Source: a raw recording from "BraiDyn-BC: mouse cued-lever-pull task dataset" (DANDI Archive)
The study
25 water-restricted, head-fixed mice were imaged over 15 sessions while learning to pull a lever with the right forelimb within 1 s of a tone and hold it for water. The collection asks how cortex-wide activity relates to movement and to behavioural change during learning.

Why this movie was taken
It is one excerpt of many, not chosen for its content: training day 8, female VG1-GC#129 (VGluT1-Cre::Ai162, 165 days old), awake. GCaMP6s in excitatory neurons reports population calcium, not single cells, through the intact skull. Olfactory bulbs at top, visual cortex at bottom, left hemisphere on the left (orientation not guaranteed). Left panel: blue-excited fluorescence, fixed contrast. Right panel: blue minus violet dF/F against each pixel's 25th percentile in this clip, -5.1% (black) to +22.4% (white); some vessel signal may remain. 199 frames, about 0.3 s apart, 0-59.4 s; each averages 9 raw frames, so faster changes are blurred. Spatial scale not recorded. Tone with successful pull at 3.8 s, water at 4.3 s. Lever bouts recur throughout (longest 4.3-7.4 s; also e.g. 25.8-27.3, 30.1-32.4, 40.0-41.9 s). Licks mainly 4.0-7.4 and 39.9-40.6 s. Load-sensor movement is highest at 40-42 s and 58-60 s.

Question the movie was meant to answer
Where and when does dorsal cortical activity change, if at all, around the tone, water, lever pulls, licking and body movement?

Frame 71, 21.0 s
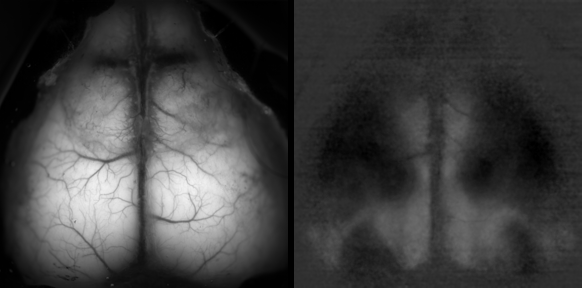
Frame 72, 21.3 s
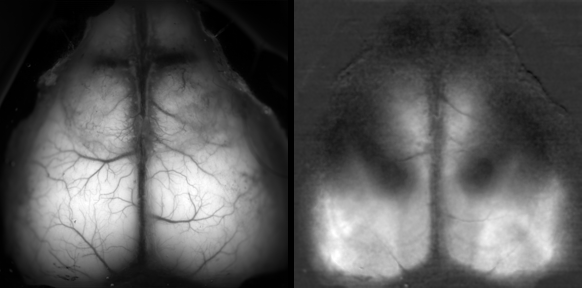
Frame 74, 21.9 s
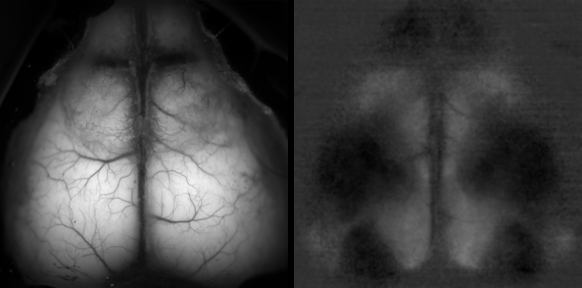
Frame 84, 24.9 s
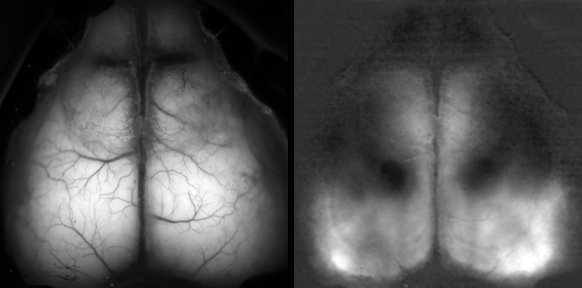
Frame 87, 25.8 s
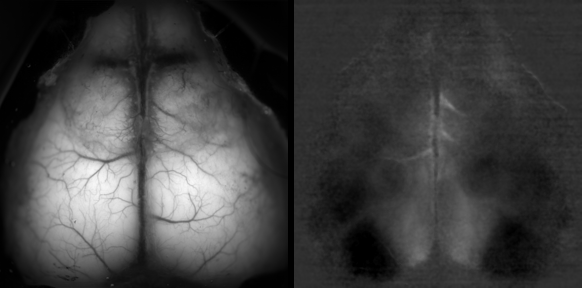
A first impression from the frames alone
Visual cores are silent just before a burst as well as after it: an off-on-off sequence in an awake mouse. Seen: at 21.0 s the paired visual cores are dark inside a brighter rim. At 21.3 s all visual cortex is bright. At 21.9 s the same cores are dark again, and they rebound by 22.2-22.5 s. At 52.2 s very dark cores precede the 52.5 s burst, and at 38.1 s part of posterior visual cortex is dark before 38.4 s. The notes stress collapse and rebound but not silence beforehand. Inference: local visual cortex may pass through brief off-periods followed by synchronous on-periods, through cortical recurrence or thalamic rebound, in an animal that moves often. Gradual build-ups near 30.0 and 45.6 s show that not every burst begins this way. The speed is also surprising for GCaMP6s. Aliased faster rhythms, aberrant synchrony in this GCaMP line and blinks remain possible.

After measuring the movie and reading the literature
Visual cortex often dips before a brief burst
In one awake mouse, 16 of 27 brief bursts of visual-cortex activity in three one-minute clips started from an unusually low level in the previous 0.9 s, but the dip was not reliably confined to the visual core, true silence was not shown, and the full low-high-low sequence occurred in only 5 of 27.

First, what went against the claim. A dip confined to the visual core before a burst is not more frequent than the core's and rim's own fluctuations predict: 4 of 9 bursts here (p=0.18), 10 of 27 in this mouse (p=0.15), 3 of 14 in other mice (p=0.50). The tests that would decide the mechanism, full-rate imaging, eye video and V1 with thalamic recording, cannot be run here.

What is seen is real activity. At 20.7 s both visual cores, probably V1, lie at -4 and -3% while the medial rim is near +4.5%; at 21.3 s the cores reach about 16%; at 21.9 s they are again at -3 and -2%, and they recover by 22.2 s. A similar core-dark picture precedes the 52.5 s burst. It does not precede the 38.4 s burst. Two of three cited examples therefore hold. The blue signal carries the swings, the violet signal is nearly flat, and bulb and hindlimb cortex do not flash. Averaging to 0.3 s blurs the events and could hide faster structure; the baseline sets what looks dark but cannot create a dip. Silence is not shown.

A looser claim survives in this one mouse. Ignoring the rim, the core was low within 0.9 s before 16 of 27 bursts in three clips, against about a quarter in spectrum-matched surrogates. In this clip alone (5 of 9) significance depends on thresholds; in day 6 alone it is weak; in three other mice it is 4 of 14 and not significant at the same settings. Low on both sides, the titled off-on-off sequence, occurs in 5 of 27 bursts in this mouse and 0 of 14 elsewhere. On day 2 one preceding low is broad and lasts over a second.

The likeliest reading is ordinary fluctuation during pauses. Bursts fall in low-movement periods in two of this mouse's clips, with day 2 borderline and other mice not significant. A slower decay of the rim could make the dark-core picture, although this was not tested formally. Bursts preceded a lever onset within about a second in 7 of 9 and 6 of 7 cases, but the window was chosen after seeing this clip, day 2 was borderline, the other three mice showed nothing, and most pulls had no such burst.

The source text does not describe the dips. The nearest paper opened reports V1-retrosplenial 5-Hz bouts in awake mice; biphasic arousal effects, quiet-wake up and down states and slow-phase timing of self-initiated pulls are also known. What is left is a modest, one-mouse tendency of unknown cause.

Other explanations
1. Local off-periods then synchronous on-periods, by recurrence or thalamic rebound (the first reader), 12%. For: core level low before 16 of 27 bursts in this mouse; clear core-dark examples at 20.7 and 52.2 s. Against: core-selectivity not above chance (10 of 27, p=0.15), both-sided 3 of 27; dF/F is relative to a 25th percentile, so low is not silent; on day 2 a preceding low is broad and over 1 s long. Deciding test, V1 and thalamic recording: cannot be run.
2. A 3-5 Hz visual-retrosplenial rhythm seen through averaging, 10%. For: same two areas in print. Against: 0.3 s averaging leaves 11-21% of a 3-5 Hz sine, so swings near 20% would need about 90% or more at full rate (inference). Full-rate test cannot be run.
3. Blink, eye opening or eye movement, 10%. For: bilateral, visual. Cannot be tested; no video.
4. Aberrant GCaMP events, 5%. For: brief, bilateral, above 10%. Against: mainly fronto-lateral in print; authors report none.
5. Light, motion or blood artefact, under 3%. Against: violet nearly flat, bulb and hindlimb do not flash.

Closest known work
Nearest: PMC12894671 (opened in passages). Awake wide-field voltage imaging; 5-Hz bouts in V1, spontaneous or evoked, with retrosplenial co-occurrence; evoked cycles are strong depolarisation then hyperpolarisation of all V1. Same: areas, awake. Differs: 5 Hz, voltage, no lever pulls. Left as new: only that in one mouse calcium bursts often start from a low level.
PMC9671502 (opened in passages): wide-field calcium before self-initiated lever pulls; pulls fall at particular slow-oscillation phases; visual cortex is the least early predictor. Differs: no V1 dip and burst in passages read.
PMC5883328 (opened): arousal depolarises then hyperpolarises V1. Differs: no dip beforehand.
PMC5444901 (opened): up and down states in quiet wakefulness, set by inhibition. Differs: cellular recordings.
PMC8018737 (opened): stimulus-evoked 5-Hz V1 oscillations; cites Einstein 2017 (not opened).
PMC9653484 (opened): occipital-retrosplenial pattern of REM sleep, also seen in other states.
PMC5604087 (opened): aberrant GCaMP6 events, mainly fronto-lateral.

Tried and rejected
Core-selective dip as a rule: not above chance in 0 of 6 clips and both pools. Off-on-off as a rule: 5 of 27 by core level in this mouse, 0 of 14 elsewhere. The 38.1 s example: rejected as core-specific. Regular rhythm: no autocorrelation peak near 1 s. Artefacts of blood, light, motion, clipping: not supported. Aliasing: implausible by gain.

Lever link: window -0.15 to +1.0 s was chosen after seeing this clip; here 7 of 9 (chance 0.29) and day 6, 6 of 7 (0.28), both p<0.01; 0 of 9 and 0 of 7 had an onset in the second before the burst. Narrower -0.15 to +0.6 s gives 4 of 9, p=0.06. Day 2: 60%, p=0.07. Not above chance in the other three mice (p 0.14, 0.57, 1.0). Only 7 of 16 and 6 of 15 pulls had such a burst.

Projection, averaging, excerpting: the 25th-percentile baseline is constant per pixel and cannot create a dip, but sets what looks dark. Averaging 9 frames blurs onsets and could hide faster structure. The 60 s excerpt gives few bursts. Wide-field sums depth and neuropil. Lever times are merged bouts, movement is in 2 s bins, regions were placed by eye.

